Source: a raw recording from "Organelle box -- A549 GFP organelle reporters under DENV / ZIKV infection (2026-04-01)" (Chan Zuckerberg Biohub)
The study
Live A549 human lung adenocarcinoma cells, each well carrying one GFP-tagged organelle marker (SEC61B, TOMM20, EEA1 or CLTA), were filmed by spinning-disk confocal uninfected or after Dengue or Zika virus was added, with two wells per condition. With the EEA1 marker there are 17 Dengue, 17 Zika and 16 uninfected fields; fields of one well may overlap and are not independent replicates.

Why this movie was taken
It is one field of the Zika condition in a systematic collection, not chosen for what it shows. Left: GFP-EEA1, marking early endosomes, a maximum projection that may not span the whole cell depth (gamma 0.7; brightest parts can saturate). Right: label-free phase reconstructed from brightfield, one plane. Scale 0.352 µm per pixel. Four frames, at 0, 6, 12 and 18 h after the first; filming began a few hours after virus was added, exact delay and dose not given. No channel reports which cells are infected. Cells can move, divide or detach unseen between frames. Bleaching, drift and focus are uncorrected; contrast is fixed across movies of this marker.

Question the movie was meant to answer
Do the distribution and brightness of EEA1 signal, and cell shape and number, change over 18 h in a Zika-exposed well, and how does this compare with uninfected and Dengue wells?

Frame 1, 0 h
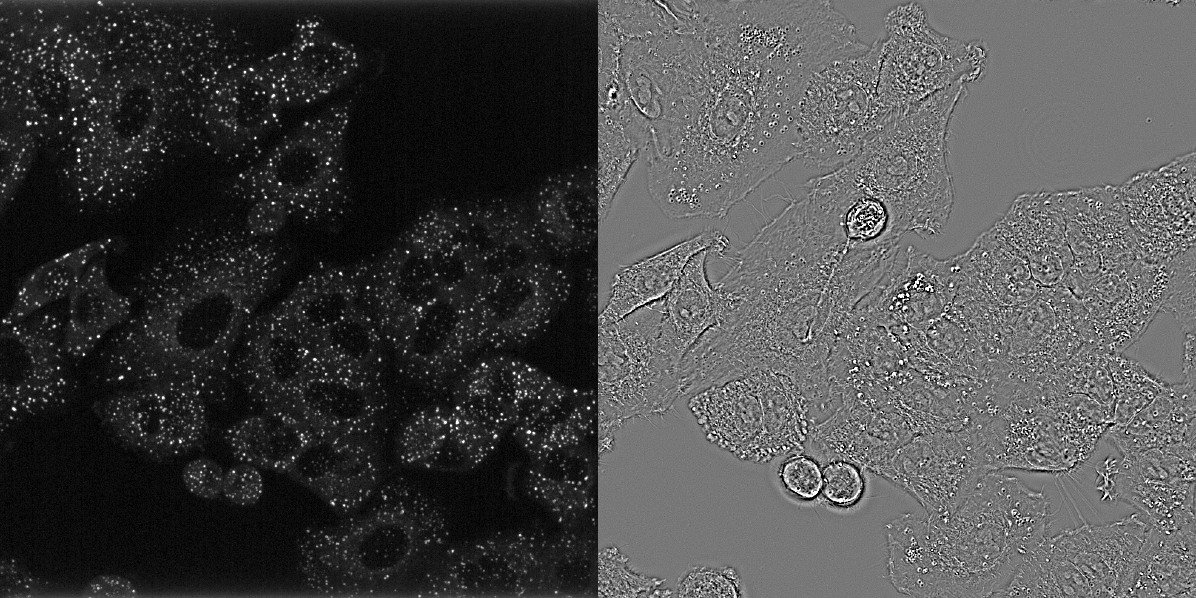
A549 cells take up membrane and cargo in vesicles that fuse into early endosomes, the sorting stations that send cargo back to the surface or on toward lysosomes. EEA1 tethers these endosomes for fusion by binding Rab5 and the lipid PI3P, so GFP-EEA1 puncta mark the membrane-bound pool and the faint cytoplasmic haze is probably unbound protein. In glioblastoma cells, Zika virus enters partly by clathrin-mediated endocytosis and needs Rab5, Rab7 and low pH (PMC7069030); flaviviruses then replicate on ER membranes. Filming began hours after exposure, so the first wave of entry may be largely over; the experiment mainly asks whether later infection alters endosomes, cell shape or survival.

At this point the endosomal system looks dispersed and intact: most cells carry many separate puncta throughout the cytoplasm around dark nuclei, without a dominant perinuclear cluster or swollen compartments. Cells differ in puncta brightness and haze, which could reflect expression, thickness or physiology, and does not identify infection. Most cells are spread in islands with open substrate between them. Two touching, equal-sized round cells, each about 13 µm across and full of puncta, are probably daughters finishing division. Another round, granular cell sits on the thin spread margin of the large central cell and trails a process about 30 µm long; it still holds EEA1 haze and some puncta. The tail suggests a cell retracting, perhaps dying, more than one in mitosis. One island cell contains conspicuous phase-bright granules or vacuoles of unknown cause.

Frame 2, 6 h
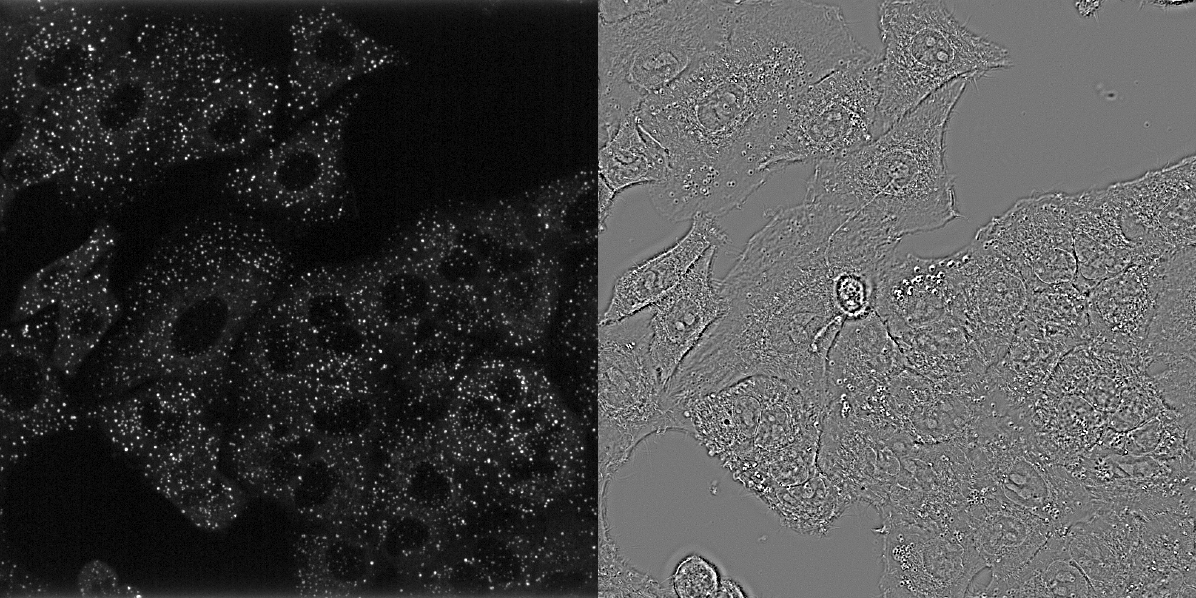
The early endosomes keep their dispersed organisation while the cells around them spread and rearrange. Separate EEA1 puncta still fill the cytoplasm, at about 7 per 100 µm² of cell area as at the start, with no perinuclear collapse or swollen compartments, so tethering and fusion are probably still supplying an ordinary sorting pool. The faint haze looks slightly weaker, which bleaching, focus or cell flattening could explain.

The two touching round cells are gone from their place, and a flattened, puncta-rich flap with two nuclei now extends the adjacent island edge. They probably respread there as daughters do after division, although detachment between frames is possible. Cells have also closed much of the gap between the central and lower islands, and cell cover has risen from about 78 to 82% of the field, showing that adhesion and motility persist.

A round, granular cell, probably the tailed one seen earlier, now sits about 28 µm away at the central cell's border, still trailing processes and with no clear EEA1 signal of its own. Six hours of rounding and the loss of EEA1 make death likelier than mitosis, but its cause is unknown. At the lower margin, where one rounded cell was partly in view, two smooth round cells now touch, and both still carry EEA1 puncta. They could be new daughters, though the field edge cuts them off. The cell with phase-bright granules persists. No infection-specific response is evident.

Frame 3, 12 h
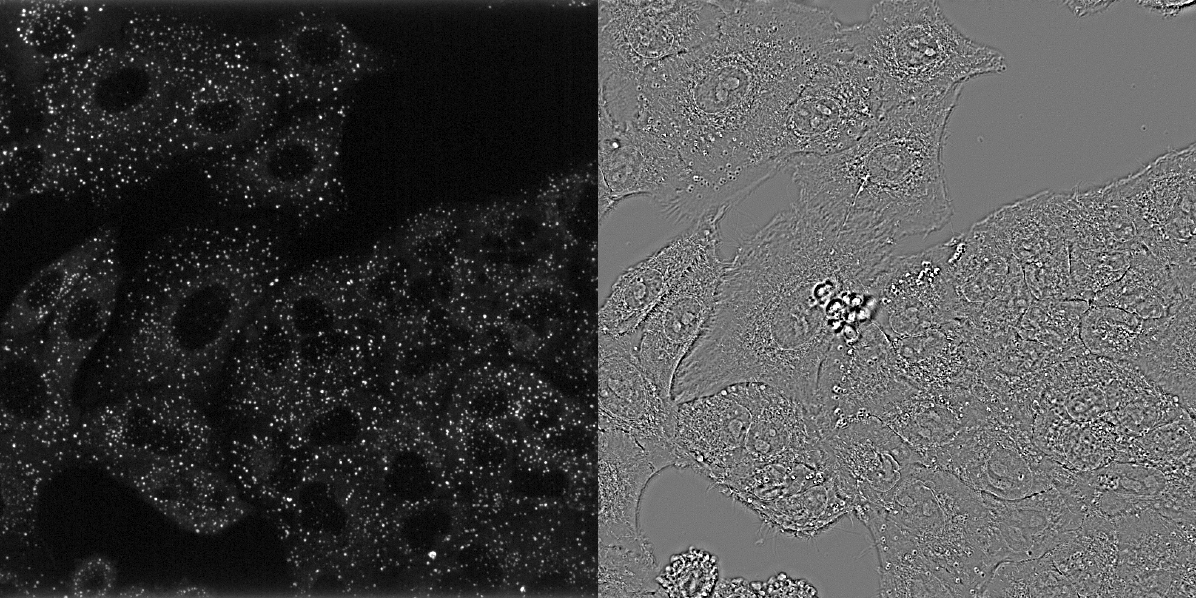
Most cells keep a working-looking early endosome network while one probable death runs to fragmentation. EEA1 puncta remain numerous and separate in the spread cells, so membrane recruitment of EEA1 persists. Small groups beside some nuclei, as in the paired cells next to the large central cell, are local and partly present earlier, and fit ordinary endosome traffic. The central cell's nucleus, seen as the EEA1-free area, has grown from about 240 to 305 µm² since the start, as a nucleus may when a cell prepares to divide, though flattening would also enlarge it.

The long-rounded cell has become, in almost the same place, a cluster of phase-bright bodies with no clear EEA1 signal of its own. This strengthens the case for death, and the fragments resemble apoptotic bodies, although no death marker confirms it. The two cells at the lower margin are different: their surfaces are now densely blebbed, but the better-seen one keeps a dark nucleus ringed by separate EEA1 puncta about as bright as those in spread cells. That intact interior fits surface blebbing in living cells, perhaps daughters respreading, better than death, though early death cannot be excluded.

Neighbours stay spread and attached, so the loss is local. Blebbed cells with an intact nucleus and puncta also occur in the uninfected wells of this experiment, so blebbing by itself does not indicate Zika infection.

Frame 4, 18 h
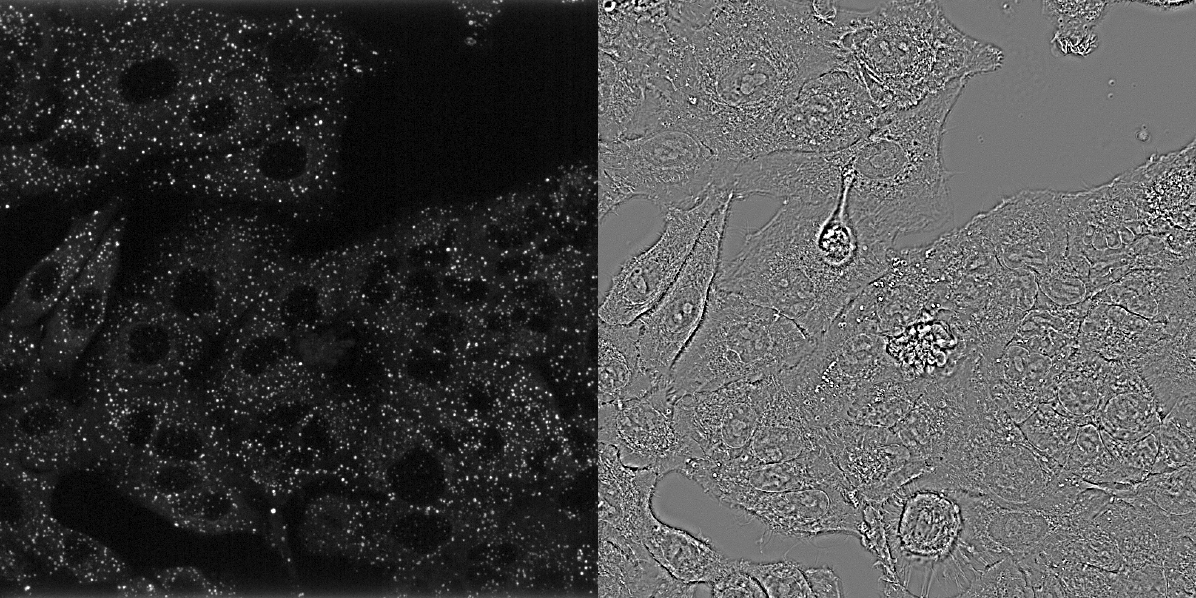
Most A549 cells still sustain a dispersed early endosome pool, while division and death appear to continue side by side. EEA1 puncta remain separate, with no collapse around nuclei or general swelling. The large central cell probably divided: its nucleus of about 305 µm² has given way to two of about 180 and 140 µm², each ringed by puncta, with a new cell border between them. The arrival of another cell is a less likely explanation.

Near the lower margin, another cell has rounded on radiating retraction fibres, with fewer distinct puncta over its haze. It is probably in mitosis, though early death is possible. Single rounded cells in the uninfected wells look the same. In other cells, EEA1 endosomes stay in the mitotic cytoplasm but are scarcer on the spindle (PMC6163544). Where the two blebbed cells lay at the field's lower edge, flattened, puncta-bearing cells now sit, so the pair probably respread, unless they detached and were replaced.

Within the island, a granular cluster now shows faint diffuse EEA1 and almost no puncta. It lies about 34 µm from the earlier fragments, which showed no EEA1 of their own, so it is more probably a second dying cell than displaced remains. The cell with phase-bright granules is probably not the one dying: a smaller group of granules and its nucleus remain beside the cluster. A tailed, round body over the divided cell may be a retracting cell or a remnant. These losses stay local, while spreading has raised cell cover to about 89%, and nothing here singles out Zika as their cause.

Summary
A549 cells sort internalised cargo in early endosomes, which recruit EEA1 to tether vesicles for fusion. From 0 to 18 h most cells kept many separate EEA1 puncta spread around dark nuclei, at a steady 7 or so per 100 µm² of cell area, so membrane recruitment of EEA1 persisted; cargo sorting itself was not measured.

Around this stable pool the culture changed. Two touching round cells, probably daughters, were gone by 6 h, when a flattened, puncta-rich flap with two nuclei lay beside their former place. Cells closed the gap between the central and lower islands by 6 h. The nucleus of the large central cell grew from about 240 to 305 µm² by 12 h, and at 18 h two of about 180 and 140 µm² lay in its territory, probably after division. Another cell had rounded on retraction fibres at 18 h, probably for mitosis.

A tailed, round cell lost its EEA1 signal by 6 h and gave way to phase-bright fragments at 12 h, consistent with death. At 18 h a granular cluster with diffuse EEA1 was probably a second dying cell. A touching pair at the lower margin blebbed at 12 h but kept EEA1 puncta, in the better-seen cell around an intact nucleus, and probably respread by 18 h.

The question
This movie answers the question for one field. All four frames show a dispersed EEA1 pattern, without general swelling or perinuclear collapse. Haze dipped slightly at 6 h and recovered, median puncta brightness did not change, and only the brightest tenth dimmed by about 13%, which focus, bleaching or flattening could explain. Cell cover rose from about 78 to 82, 85 and 89% of the field. Cell number probably rose, but it was not reliably counted and cells can cross the field edges. Rounding and probable death stayed local.

Two uninfected, two Dengue and one other Zika field were compared. All showed the same dispersed puncta, without general collapse or swelling. Puncta density was 5.7–6.9 per 100 µm² in the uninfected fields, 4.9–6.7 in Dengue and 6.0–6.7 in the other Zika field, so the 6.8–7.2 here is no loss, and the small differences lie within field-to-field spread. Cell cover rose in every field, including the uninfected ones (61 to 92% and 64 to 90%), from different starting densities. Mitotic-looking and blebbed cells also occurred without virus. No Zika-specific change was found, but a few fields cannot exclude a small one, and infection is unmarked. In one study of A549 cells, Zika cytopathic change began only around 24 h after infection at one infectious unit per cell (PMC9431523), so this movie may end before or near that point; it could also hold few infected cells.

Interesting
1. A cell with phase-bright granules kept its nucleus and a smaller group of granules at 18 h, beside the cluster with diffuse EEA1. The cluster is therefore more probably a neighbour that died, with EEA1 released from membranes, than the granular cell itself. Confidence is low. Frequent imaging with a caspase reporter, lipid and lysosome dyes, and viral antigen staining afterwards would test this.

2. The rounded cell at 18 h has about a third as many clear puncta per area as the paired round cells at 0 h. Single rounded cells in the uninfected wells look similarly sparse, so this is probably a feature of mitosis and not of Zika exposure; EEA1 might partly leave membranes and return by the end of division, although thickness and focus also differ. Confidence is low. Z-stacks with DNA and PI3P markers would test it.

3. The large central cell probably divided after many hours in the Zika well, its nucleus first enlarging and then being replaced by two smaller ones, suggesting exposure did not block its cell cycle. Confidence is fairly high for division, but its infection status is unknown. Nuclear tracking followed by NS3 or envelope staining would show whether infected cells divide.

